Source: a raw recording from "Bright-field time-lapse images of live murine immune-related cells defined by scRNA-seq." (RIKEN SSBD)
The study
The depositors filmed single live mouse cells, then isolated each with an automated cell picker and assigned its type by single-cell RNA sequencing. One set covers three cell lines (T cell, leukemia, hematopoietic progenitor); another covers primary blood CD4+ T, CD8+ T and B cells.

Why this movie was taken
It is one of many in a collection pairing label-free movies with sequencing-defined cell types, and was not chosen for any event. This cell was typed as the leukemia line; the three lines were apparently imaged as a mixture (inferred from the file name). Greyscale bright field, Nikon Ti2-E inverted microscope, 20x objective, one focal plane; brightness is optical contrast and depends on focus, not a reporter. 30 frames, 1 min apart, 0 to 29 min. The field is 32 x 32 µm, enlarged 4x from 100 x 100 px (0.08 µm per pixel as shown), with fixed contrast and no frames averaged or dropped. The crop appears to be re-centred on the cell in each frame (inferred), so travel cannot be measured and surrounding objects may shift. No treatment or control is recorded; medium, temperature and substrate are unknown.

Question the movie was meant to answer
No specific question is recorded; what do this cell's outline, surface and internal texture look like over 29 min, and do they change?

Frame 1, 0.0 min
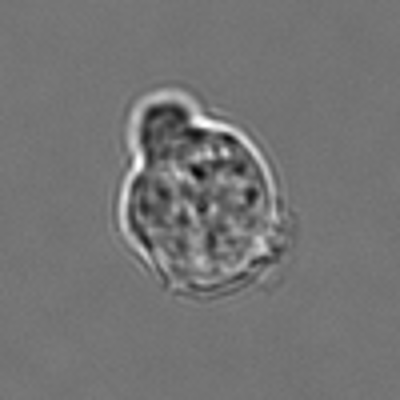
The subject is a single mouse leukemia-line cell, a blood-lineage cell whose shape depends on a contractile actomyosin cortex beneath its plasma membrane. In such cells generally, cortical tension and internal pressure favour rounding, while local actin polymerization pushes out thin lamellae and local cortical weakening or contraction produces blebs or a knob-like rear, the uropod. With no label or treatment, the movie asks how stable this surface and the cell's granular interior are over 29 min; the sequencing supplies identity, not a mechanism.

At the start the cell is asymmetric rather than resting as a sphere. Its body is roughly 12–14 µm across and carries a rounded lobe about 5 µm wide, set off by a constricted neck. The lobe is textured inside and broadly continuous with the body, so cytoplasm evidently fills it; a uropod or an older bleb both fit, and one frame cannot choose between them. The opposite margin is thinner and frayed at one corner, probably a flatter, ruffling edge, which would make the cell front–rear polarized. The mottled interior suggests many vesicles, granules or mitochondria, but no nuclear boundary is clear. The continuous outline argues against gross lysis or fragmentation.

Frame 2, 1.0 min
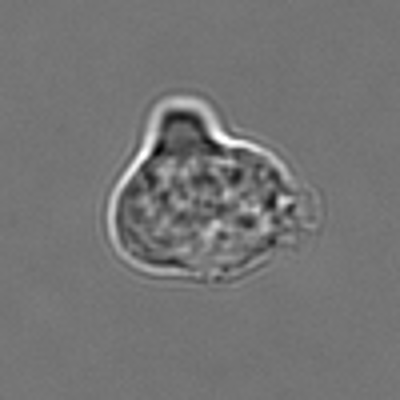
The cell is crawling, with the lobe at its rear, while it remodels its cortex. Against the fixed texture of the background it has shifted about 4 µm in this minute, directly away from the lobe; the rear moved up a little more than the front advanced, so the body has become wider and shorter. In other leukocytes and leukemic cells, a contractile uropod trails behind an actin-rich leading edge (PMC3619129, PMC7010256). A lobe trailing in this way favours a uropod over an older bleb, though one step cannot settle it.

The neck of the lobe has opened, leaving a broad-based cone about 5 µm wide at its blunt tip, probably because the actomyosin constriction there relaxed or moved. The lobe's interior has turned from textured to nearly smooth, suggesting that organelles have left it or shifted out of focus.

At the frayed corner, the cell has extended a faint, thin-edged protrusion roughly 2 µm beyond the granular body. Its low contrast suggests a thin, organelle-poor lamella, probably actin-driven, though a small bleb is possible. It lies to one side of the path rather than at its centre, so the leading side is broad. The granules have rearranged too much to follow individually at this interval.

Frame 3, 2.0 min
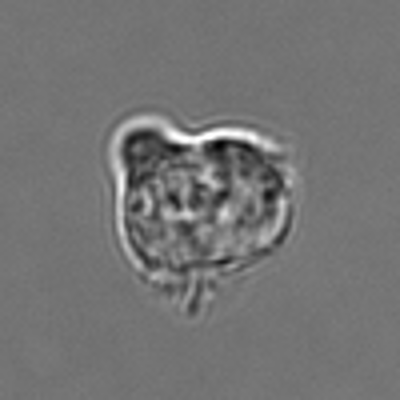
The cell has crawled about 9 µm in a minute, again with the lobe behind it, and cytoplasm has shifted between lobe and body. Front and rear advanced by similar amounts, so the whole cell moved rather than just stretched. The lobe has shortened from about 4 to 2 µm above its shoulder while staying about 5 µm wide, and faint texture has returned inside it, so organelles have probably re-entered its base. Shortening without pinching off fits cortical contraction drawing the rear in, though tilt could also foreshorten it.

The lobe now sits about 25–30° further around the margin, and the direction of travel has turned about 20° the same way. The cell has therefore probably steered, its rear swinging round to follow, rather than rolled over. The thin protrusion at the frayed corner has largely gone, leaving only a small frayed edge.

On the leading side, away from the lobe, the cell now bears a tuft with a thin strand reaching about 3 µm, where the outline was only slightly broken before. Its place ahead of a crawling cell makes actin-rich filopodia or ruffles likely and retraction fibres, which trail behind, less so.

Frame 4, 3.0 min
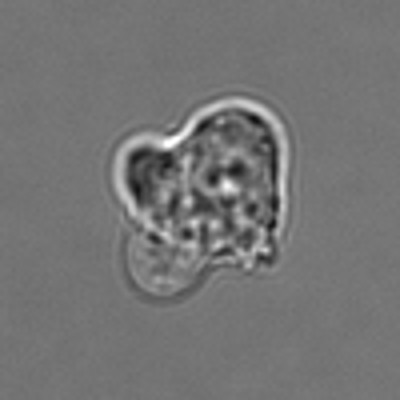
The cell has pushed out a large new protrusion while crawling about 5 µm with the lobe still trailing. The pocket is smooth and rounded, about 6–7 µm wide and 4–5 µm long, and rises from the flank between the lobe and the leading side. The granular cytoplasm stops near its base, leaving it pale with faint internal texture. Probably this is a bleb: the membrane separated from weakened cortex and pressure drove in organelle-poor fluid, a step that in other cells takes tens of seconds (PMC9337749). A thin, actin-driven lamella would also look pale; its rim contrast differs from the body's, so it may lie at another height. Prompt retraction would favour a bleb, spreading a lamella.

The older lobe persists about 5 µm wide, set off again by a deeper cleft, while the body bulges into a dome beside it, suggesting contraction across the cleft. The lobe and the direction of travel have again turned by a similar angle, about 20°, so the cell's axis is steering as a whole. The tuft's strand has gone, and a ruffled corner lies at the leading side. The pocket and dome show true deformation on top of this turning.

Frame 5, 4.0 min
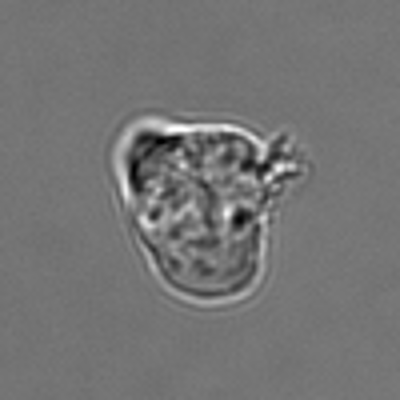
The cell has replaced its pale pocket with a different protrusion and crawled another 3 µm away from the lobe. Only about a third of the ground the pocket covered is still occupied, so much of it was withdrawn within a minute. The broad, rounded end about 8–9 µm wide that now projects lies mostly on fresh ground a few micrometres ahead, contains granules and has a continuous rim like the body's. Some of the pocket may have merged into it, but prompt withdrawal is the test I proposed for a bleb and modestly favours that origin. The broad end is probably a cytoplasm-filled pseudopod.

The rest of the cell has smoothed into a tapered body about 12 by 15 µm. The cleft between lobe and dome has flattened, leaving one blunt corner at the trailing side, probably the lobe drawn down. This argues for relaxation or redistribution of cortical contraction there.

On the leading side the cell now carries a forked tuft reaching about 3 µm, probably filopodia or folded ruffles. Broad end and tuft point about 100° apart, either side of the forward half of the cell, so more than one region is protruding while the rear stays smooth.

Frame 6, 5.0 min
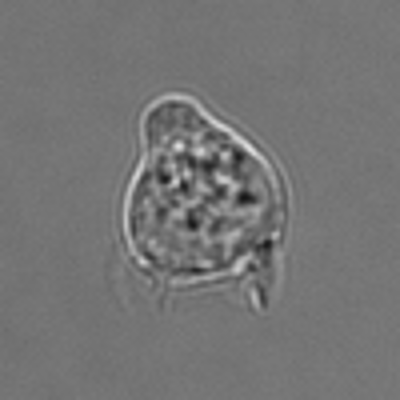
The cell has surged about 9 µm toward its broad end, drawing out its rear behind it. The broad end has not withdrawn: nearly all the ground it covered a minute ago is still under the cell, and the leading margin now lies about 9 µm further on as a nearly flat edge about 6 µm long. The broad end was therefore the front that won, and cytoplasm has followed it forward. Of the two protrusions, the tuft that lay to the side is no longer where it was.

At the trailing side, a rounded lobe about 4–5 µm wide and 4 µm long stands where the blunt corner was, probably the uropod-like rear drawn out again as the body moved ahead. It holds fine texture but few coarse granules. The rear moved somewhat less far than the front, which fits this stretching.

Beyond the flat leading margin, the cell shows faint edges and strands extending about 2–3 µm at both corners. Ahead of an advancing front, these are probably thin lamellae or folded membrane, with actin polymerizing beneath them. Coarse granules now concentrate in the middle of the body, leaving finer texture near the margin; a focus change could contribute.

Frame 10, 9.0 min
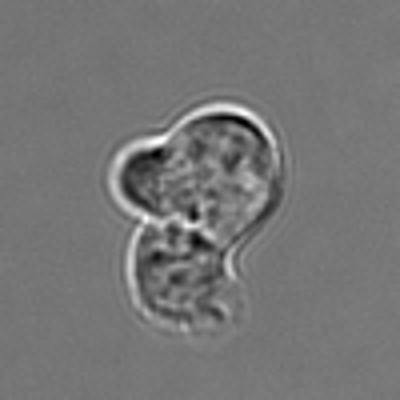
The cell has crawled on about 20 µm in 4 min while splitting its body into two compartments, and the lobe has stayed at the rear throughout. At 6 min the front barely advanced while the rear caught up, and a strongly refracting band appeared just inside the leading margin, probably membrane folded by this shortening. A cleft then formed beneath the lobe at 7 min, deepened at 8 min and gained an opposing indentation by 9 min, leaving a waist about 7 µm wide in a cell about 18–19 µm long.

The long axis lies across the path. Beside the rear lobe, a smooth dome stands on one side and a granular, frayed compartment on the other, so the cell probably extended two competing arms, with cortex contracting between them. The lobe stayed recognisable throughout, broadening to about 6 µm. Its persistence and trailing position favour a uropod over a transient bleb. Coarse granules had gathered in the frayed compartment by 8 min, leaving finer texture in the dome, although focal height may contribute.

The smooth domes are thus not the cell's front as a pair: one of them is its tail. A cleavage furrow is another candidate for the waist, but neither chromosomes nor daughter nuclei are visible.

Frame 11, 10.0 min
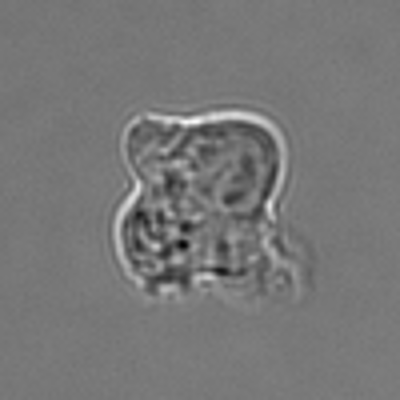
The cell has relaxed its waist and surged forward by about 14 µm, close to a full body length and its fastest minute so far. The neck has widened from about 7 to 10 µm, and the former long axis has shortened from about 19 to 15 µm, probably because the contractile band slackened and cytoplasm flowed back through. A furrow that reopens weakens the cleavage reading and favours a transient constriction between two arms, although tilt could account for some of the shortening.

At the frayed end, the cell has spread a faint, folded veil about 3 µm beyond one corner, on the side toward which it is moving. This is probably an actin-driven lamella or ruffle at the leading edge. At the opposite side the lobe has shrunk to a blunt corner, so the tail is drawn in while the cell moves fast.

Coarse granules remain gathered on one side of the lower compartment, so the narrow neck alone was probably not holding them back; cytoskeletal anchoring or nuclear crowding could contribute. A rounded, smoother area about 5–6 µm across, with a few darker patches, now shows in the larger dome. It may be an interphase nucleus, but focus could create that outline.

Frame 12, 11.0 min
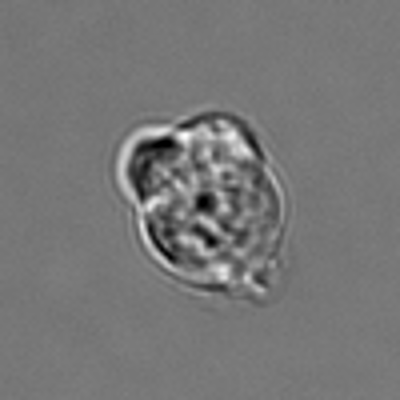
The cell has pulled itself into a more compact, rounded body while crawling about 9 µm, and its path has swung to one side. The rear moved about 10 µm against about 7 µm for the front, so probably cortical tension drew the tail up after the previous surge. The waist has gone, leaving an oval about 12 by 14 µm. Its outline is nearly a fifth smaller and its edge contrast stronger, which suggests a thicker cell, though tilt or a focus change could contribute.

From the blunt corner, the cell now bulges a smooth lobe about 6–7 µm wide and 3 µm high, clefted at both sides; the neighbouring dome has narrowed to a cap about 8 µm wide. Their opposite rim contrasts suggest that they lie at different heights. The lobe has re-formed at the trailing side but oblique to this minute's path, probably because the tail lags when the front turns.

The frayed end has gathered into one tuft about 2–3 µm long, nearly opposite the lobe, so the leading veil has probably retracted or folded. Coarse granules now lie near the cell's centre, which weakens my suggestion of stable anchoring. The possible nucleus is no longer distinguishable and remains unconfirmed.

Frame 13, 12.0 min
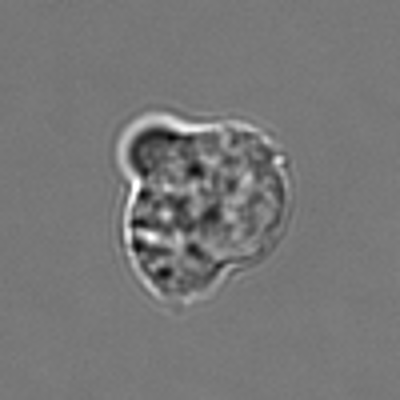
The cell has abandoned its brief rounding and broadened across its path, crawling only about 3–4 µm. The rear came up about 3 µm while the front gained about 1 µm, so cytoplasm was probably pushed sideways as cortical tension shifted. The cap beside the lobe has flattened, and the flank beyond it bulges into a broad dome. A new notch separates this dome from a tapered compartment roughly 6–7 µm wide, which lies near the former tufted end. Dome and compartment sit either side of the direction of travel, as two leading bulges would.

The lobe remains directly behind, about 5–6 µm wide and rounder, with its rim now continuous with the neighbouring margin. Its persistence at the trailing side again argues for a uropod against a bleb that simply inflates and retracts.

Inside, coarse granules lie along one flank and in the tapered compartment, leaving finer texture in the dome. A curved boundary runs about 1 µm inside the dome's edge near the notch; it may be old cortex beneath lifted membrane, the base of a thin lamella, or part of the nuclear edge.

The tuft has gone from its former corner. A bright nub about 1 µm across, higher on the dome, could be its remnant or a new fold.

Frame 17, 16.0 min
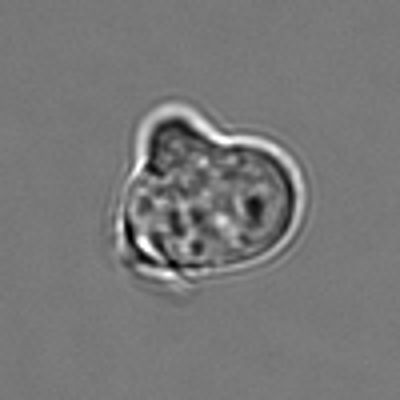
The cell keeps its lobe at the rear while it crawls about 15 µm in 4 min and rebuilds its front. Actin-driven ruffling probably produced the ragged projections that spread across roughly 7 µm of the leading margin at 13 min, when the front gained most ground. They had gathered into a tuft on one flank by 14 min, and a granular nub lay further back by 15 min. The nub stood within about 2 µm of the spot the tuft had held on the substrate, so the cell may have crawled past its own ruffle, leaving it to slide rearward along the flank.

The other flank's inner boundary persisted through 13–15 min, with fine folds at 14 min. This favours a thin lamella over the nuclear edge I considered at 12 min. By 16 min that flank has become a smooth, thick-rimmed dome, probably because the veil withdrew or cytoplasm filled it; focal height may contribute. Crossing bands at the opposite corner suggest folded membrane.

The lobe's neck tightened at 14 min and reopened into a broad base, suggesting adjustable cortical contraction around a uropod-like tail. A dark body about 1.5 µm wide in the dome could be a nucleolus or a vesicle.

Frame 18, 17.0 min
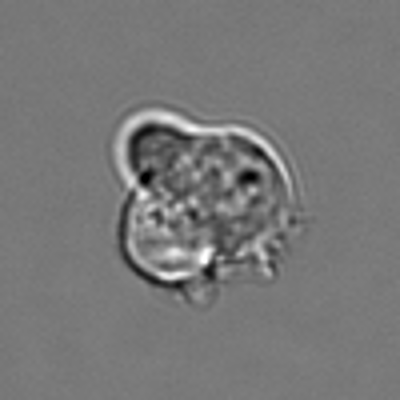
The cell has almost stopped, moving less than 2 µm, and its margins have drawn in around a rounded compartment beside the lobe. The compartment is about 7 µm wide, and its end is smooth and poor in coarse granules. About 90% of the ground it covers already lay beneath the cell a minute ago, where the crossing bands suggested folded membrane, and the corner beyond it has pulled back slightly. So it has mostly been carved out by clefts on either side rather than pushed outward. Its reversed rim contrast suggests a different height from the lobe; a bleb or pseudopod lifting away from the substrate is possible.

The lobe persists, about 6 µm wide, with its cleft against the compartment tightened. Meanwhile the dome's smooth margin has given way to ragged projections along roughly 7–8 µm, with a faint 2 µm bleb-like pocket nearby. These are probably actin-driven ruffles or filopodia, so surface activity continues although the cell is making little headway.

The lobe and the dark body, if it is the same one, have shifted in the same rotational direction, so the cell has probably turned modestly in place. The body's survival fits a nucleolus or a vesicle.

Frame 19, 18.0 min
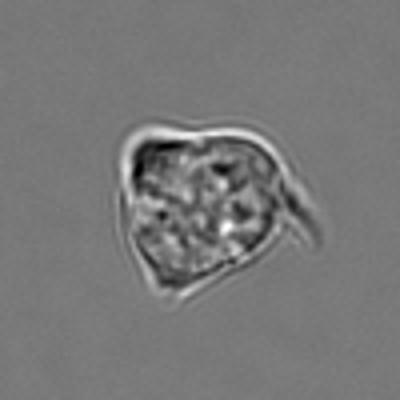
The cell remains stalled, moving between 1 and 2 µm, and has drawn in its bulges to an angular shape about 13 µm across. Probably cortical tension rose broadly while one site kept extending. The compartment has collapsed into a tapered corner within a minute, giving up about a third of its ground, and granular texture now reaches almost to its tip. That fits a bleb being retracted and refilled with organelles, though tilt could also account for its changed rim.

The lobe has flattened to a blunt shoulder beside a shallow notch, so the tail has not kept a constant form even though its site persists. With the tail flattened and the cell making no steady headway, its front–rear polarity has probably weakened for the moment.

The ragged margin has become a nearly straight edge about 10 µm long, and from its far end the cell extends a narrow process about 5 µm long and 1 µm wide. Probably the ruffles gathered into a folded sheet seen edge-on; a retraction fibre or a thin pseudopod is also possible.

The dark body has become a wedge with another dark patch nearby, so its identity across frames, and the nucleolus reading, are now less certain.

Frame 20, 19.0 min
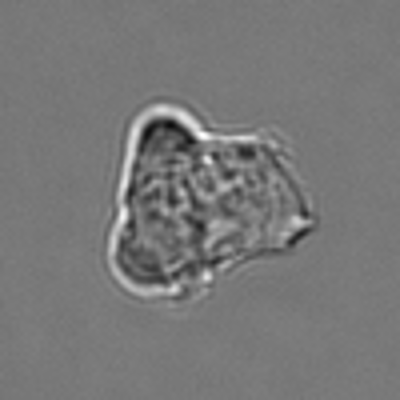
The cell has begun to move again, about 3 µm, and has raised two rounded lobes. Probably cortical tension eased at those sites and pressure refilled them. The blunt shoulder at the rear has risen again into a lobe about 5 µm wide and 2–3 µm high. The tapered corner has rounded into a second lobe about 6 µm wide, and this one pushes onto new ground in the direction of travel, so it is acting as a leading bulge while the first is the re-formed tail. A shallow notch separates them.

The narrow process is no longer separate. The body now tapers to a small folded tip near its former position, and this tapered region lies largely over ground that body and process already covered. Probably cytoplasm filled the process's base or the sheet turned more face-on, rather than the region spreading afresh. This makes a simple retraction fibre less likely. Faint edges and finer texture there suggest a thinner, perhaps flattened region, with the cell now about 16 µm long, although focus may contribute. A small folded cluster beside the second lobe is probably a ruffle or gathered membrane. The granules cannot be matched individually.

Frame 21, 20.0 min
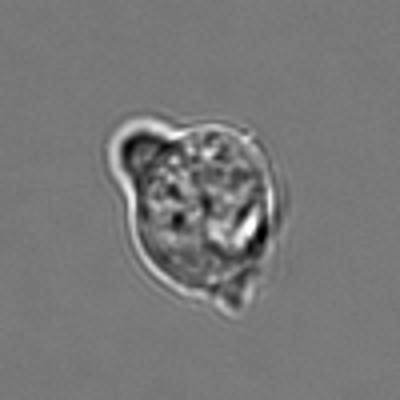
The cell has resumed its earlier course, crawling about 4 µm with the lobe directly behind, and has rounded its main body to about 11 by 14 µm. Probably cortical tension drew the tapered side extension inward. A smaller outline and stronger internal contrast suggest that the cell is now thicker, though tilt or focus could contribute. Where the tapered side has withdrawn, a strongly refracting band about 3–4 µm long lies just inside the margin. It is probably membrane and cortex folded by the retraction; a vacuole is less likely, given its straight, paired light and dark edges.

The cell has kept one lobe, about 5 µm wide and 3 µm high, with a tighter neck and few coarse granules, while the second lobe has merged into a smooth flank. So the bulge that briefly led has been absorbed, and the tail has outlasted it.

A folded tuft about 2–3 µm long now sits nearly opposite the lobe, pointing in the direction of travel, either the former tip swung round or the earlier cluster drawn out. This restores a two-ended shape in which the tuft marks the front and the lobe the rear, after the brief stall.

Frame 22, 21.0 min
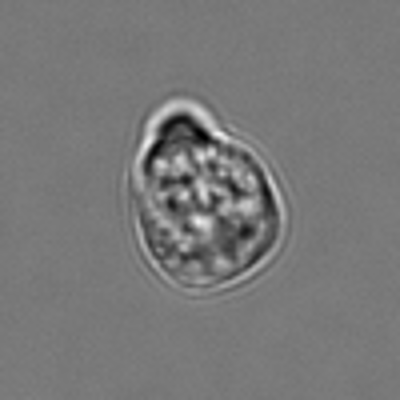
The cell has taken up its folded surface and settled into a smooth, rounded body about 12 by 13 µm with a single lobe, its simplest outline so far, while crawling about 7 µm. The rear advanced about 7 µm and the front about 5 µm, so the tail closed up on the front and the outline became the smallest yet. The tuft and the strongly refracting band have both gone within a minute. This favours folded membrane over a vacuole for the band; probably the cortex pulled the folds in or the surface spread them flat, although a tilt or focus change could hide them.

The lobe keeps its width of about 5–6 µm and height of about 3 µm but is now more conical, its neck eased on one side into a sloping shoulder. It sits roughly 25–30° further round the margin, and the path has turned the same way, so the cell has probably steered.

Coarse, mottled texture fills the body almost evenly yet stops at the lobe's base, so the tail still largely excludes organelles, perhaps behind a cortical actin barrier. Visible ruffling has paused, but advance has not: a smooth margin leads, so pressure-driven expansion or a lamella too thin to see may be carrying the front.

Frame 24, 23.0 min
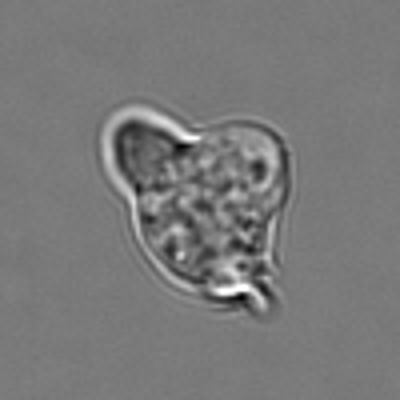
The cell has crawled about 15 µm in 2 min, ending its pause in ruffling. By 22 min, after nearly 10 µm in one minute, it had spread a thin, ribbed veil about 2–3 µm deep along roughly 12 µm of its leading margin, probably an actin-driven ruffle or lamella. A minute later the veil had collapsed into a strongly refracting fold and a short bent tuft, as if contraction bunched the membrane there.

The lobe, still at the rear, first lengthened to about 4–5 µm above a tightened neck as the body pulled ahead, then widened to about 7 µm as its base opened, with granules entering only the base. Beside it the flank bulged into a dome about 7 µm wide, probably pressure-driven; its opposite rim contrast suggests a different height. By 23 min the path had swung toward a line between dome and tuft, so dome and veil may have been competing fronts.

Between 22 and 23 min, a dark body about 1–1.5 µm wide hardly moved within the cell while the lobe swung roughly 20–25°, favouring local deformation over rigid rolling. It could be a vesicle or a nucleolus.

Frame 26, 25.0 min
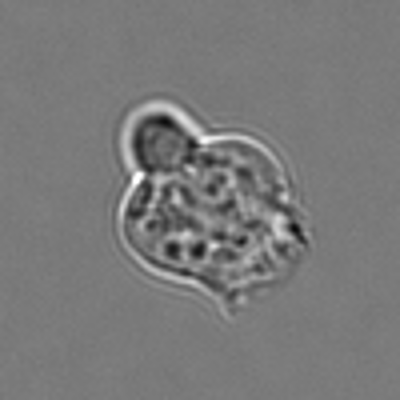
The cell has closed off its tail lobe again while it refolds its leading edge, crawling about 7–8 µm in 2 min. The neck tightened from about 7 to 5–6 µm by 24 min, leaving a rounded lobe about 5 µm wide and nearly free of coarse granules. A sharp boundary now crosses its base, consistent with contraction plus a cortical actin barrier retaining organelles in the body, although overlap at different heights could also draw such a line.

The neighbouring dome merged by 24 min into a body about 13 µm across, its rim now matching the rest, so tension probably drew it in and the front consolidated elsewhere. The terminal fold and tuft opened into fine projections along roughly 8 µm of the leading margin; by 25 min these had gathered into two pointed corners with a faint, ribbed edge between them. The corners lie either side of the direction of travel, so the edge they frame is probably an actin-driven veil or ruffle at the front.

Two dark bodies about 1–1.5 µm wide now lie together in the body, to one side of the path. Neither can be traced securely to the earlier one; vesicles or granules seem likelier than nucleoli, without a visible nuclear boundary.

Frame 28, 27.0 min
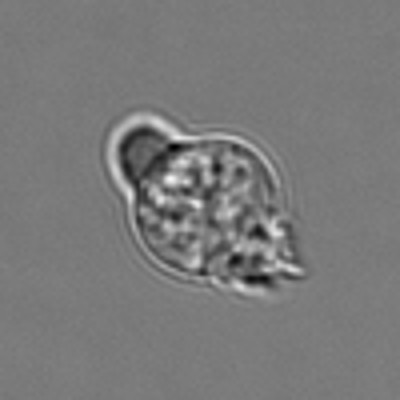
The cell has crawled about 14 µm in 2 min, drawing in its tail lobe and pushing it out again while its front gathered and narrowed. By 26 min the cleft on one side of the lobe had vanished and the other had eased, leaving a cone on an oval body about 12 µm wide. A minute later the lobe was rounded again, about 5 µm wide and 3–4 µm high. This probably reflects a shift in cortical tension at its base.

Coarse granules never entered the tip, even when the neck was open. They stop at a sharp arc that continues the body's curve beneath the lobe, as expected if a cortical band retained them. The lobe's lasting place at the rear favours a uropod, but granule exclusion is not diagnostic: some leukemic B cells instead gather endocytic vesicles in the uropod (PMC9763939). A bleb lifted from retained cortex at the rear, or overlap at different heights, remains possible.

At the front, the two corners and veil had gathered into a short frill by 26 min, then narrowed into a folded fan with fine strands. Frill and fan each faced the way the cell was moving, probably the same ruffling edge as the path swung. The paired dark bodies were lost at 26 min, so similar patches now cannot be matched to them.

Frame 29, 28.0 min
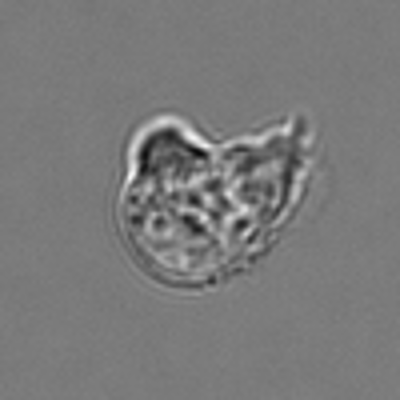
The cell has slowed to about 2 µm in this minute, closed its rear up on its front, and opened a new protrusion to one side. The folded fan at the front has gone; instead, a pointed flap reaches about 6–7 µm beyond a new notch beside the lobe, and a ragged edge runs from its tip back toward the fan's former site. Nearly half of the flap's side of the cell lies on fresh ground. Probably actin polymerization unfolded and extended this veil, with some cytoplasm entering its base, so ruffling has moved round from the front to a flank. The tip and the lobe have approached each other round the margin, moving in opposite directions, so a turn of the whole cell cannot explain the change, although tilt may contribute.

The lobe, still trailing, has broadened to about 6 µm and slopes into the body on its outer side. The sharp arc beneath it has disappeared and fine texture now fills its base, though its tip remains poor in coarse granules. This fits relaxation of a contracted cortical band and refilling with cytoplasm; the end of an optical overlap is equally possible, so the barrier reading remains unproven.

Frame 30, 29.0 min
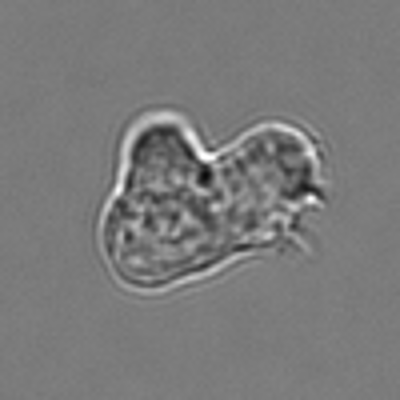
The cell has filled its flap with cytoplasm, turning a pointed, probably actin-driven sheet into a rounded compartment about 7–8 µm wide, and has lengthened to about 18 µm. More than half of this arm stands on new ground, while the cell as a whole moved about 3 µm, the front gaining twice as much as the rear. Mottled texture now runs into the arm and its rim matches the body's. Probably pressure drove cytoplasm into the unfolded membrane while cortex formed beneath it; tilt or focus could contribute.

The ragged margin has become a smooth, straight edge, as if pulled taut, leaving short spikes and a strand about 2–3 µm long at the arm's outer corner, probably ruffles or filopodia.

The lobe keeps its 5–6 µm width and rises about 4 µm, with fine texture now nearly to its tip and no arc at its base. This supports refilling over renewed exclusion. A dark body about 1.5 µm wide beside the sharpened cleft may be a vesicle or folded membrane.

Over 29 min, then, the cell crawled about 140 µm on a nearly straight path, trailing a uropod-like lobe and repeatedly rebuilding a ruffling front. It keeps a continuous outline; division was not seen.

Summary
This leukemia-line cell is crawling. The crop follows it, but the fixed texture of the background slides past: the cell covered about 140 µm net in 29 min, about 5 µm/min, on a nearly straight path. In other leukocytes, actin polymerization pushes out the front while myosin contraction draws up a tail, the uropod (PMC3619129); polarized leukemic cells share this plan (PMC7010256). None of these molecules is labelled here, so the mechanisms are inferred.

A necked lobe about 5 µm wide trailed within 45° of directly rear in 27 of 30 frames. Most veils, tufts and ruffles formed on the forward half. A pale pocket at 3 min was mostly withdrawn by 4 min, and the cell then surged toward a granule-filled broad end. Between 7 and 9 min a waist narrowed to about 7 µm between two arms lying across the path; it reopened at 10 min as the cell moved about 14 µm, its fastest minute. The cell nearly stalled from 16 to 18 min, with its lobe flattened at 18 min, then resumed the same course. At 21 min it was nearly smooth yet still advancing. A front veil spread at 22 min and bunched at 23 min. From 24 to 27 min a sharp arc separated the lobe from granular cytoplasm. By 28 min the arc had gone and a side flap had extended; by 29 min cytoplasm filled it as an arm.

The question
The movie answers the descriptive question clearly: yes, the outline, surface and internal texture all change, often within a minute, but around a persistent front–rear axis. The outline ranges from a compact body with one lobe (21 min) to a two-armed cell about 18 µm long (29 min). The surface alternates between smooth margin (16 and 21 min) and folds or strands (5, 18, 22 and 29 min). The interior stays mottled, but coarse granules regroup (5, 8 and 11 min) and often stop short of the lobe (21 and 27 min).

It only partly answers why. One focal plane confounds tilt and height with shape. A steady current cannot be wholly excluded, though the ruffled front and the stall argue for active crawling. Two other leukemia-line cells differ: one crawled about 76 µm net, usually trailing a knob, while another moved only about 12 µm and kept no fixed tail. So this persistence is not shared by every cell of the line.

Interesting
1. The lobe keeps the rear while the front is rebuilt almost every minute, even across the 16–18 min stall. This suggests that the tail stores the polarity axis. The trailing position is clear; the uropod identity is moderately sure. Ezrin and myosin reporters, with myosin inhibition, would test it.

2. Front and rear take turns. The front outruns the rear in some minutes (12–13 and 28–29 min); in others the rear closes up and the outline shrinks (10–11 and 20–21 min), sometimes with a refracting fold near the leading side (6 and 20 min). Membrane folded by contraction may be reused for the next advance. Confidence is low to moderate; faster membrane-labelled volumetric imaging could measure it.

3. The lobe excludes coarse granules behind an arc at 24–27 min, then fills with texture at 28–29 min. A contracted cortical band may act as a sieve. Confidence is low to moderate, since overlapping heights could draw the arc, and some leukemic B cells instead gather endocytic vesicles in their uropods (PMC9763939). Confocal imaging of membrane, F-actin and organelles would decide.

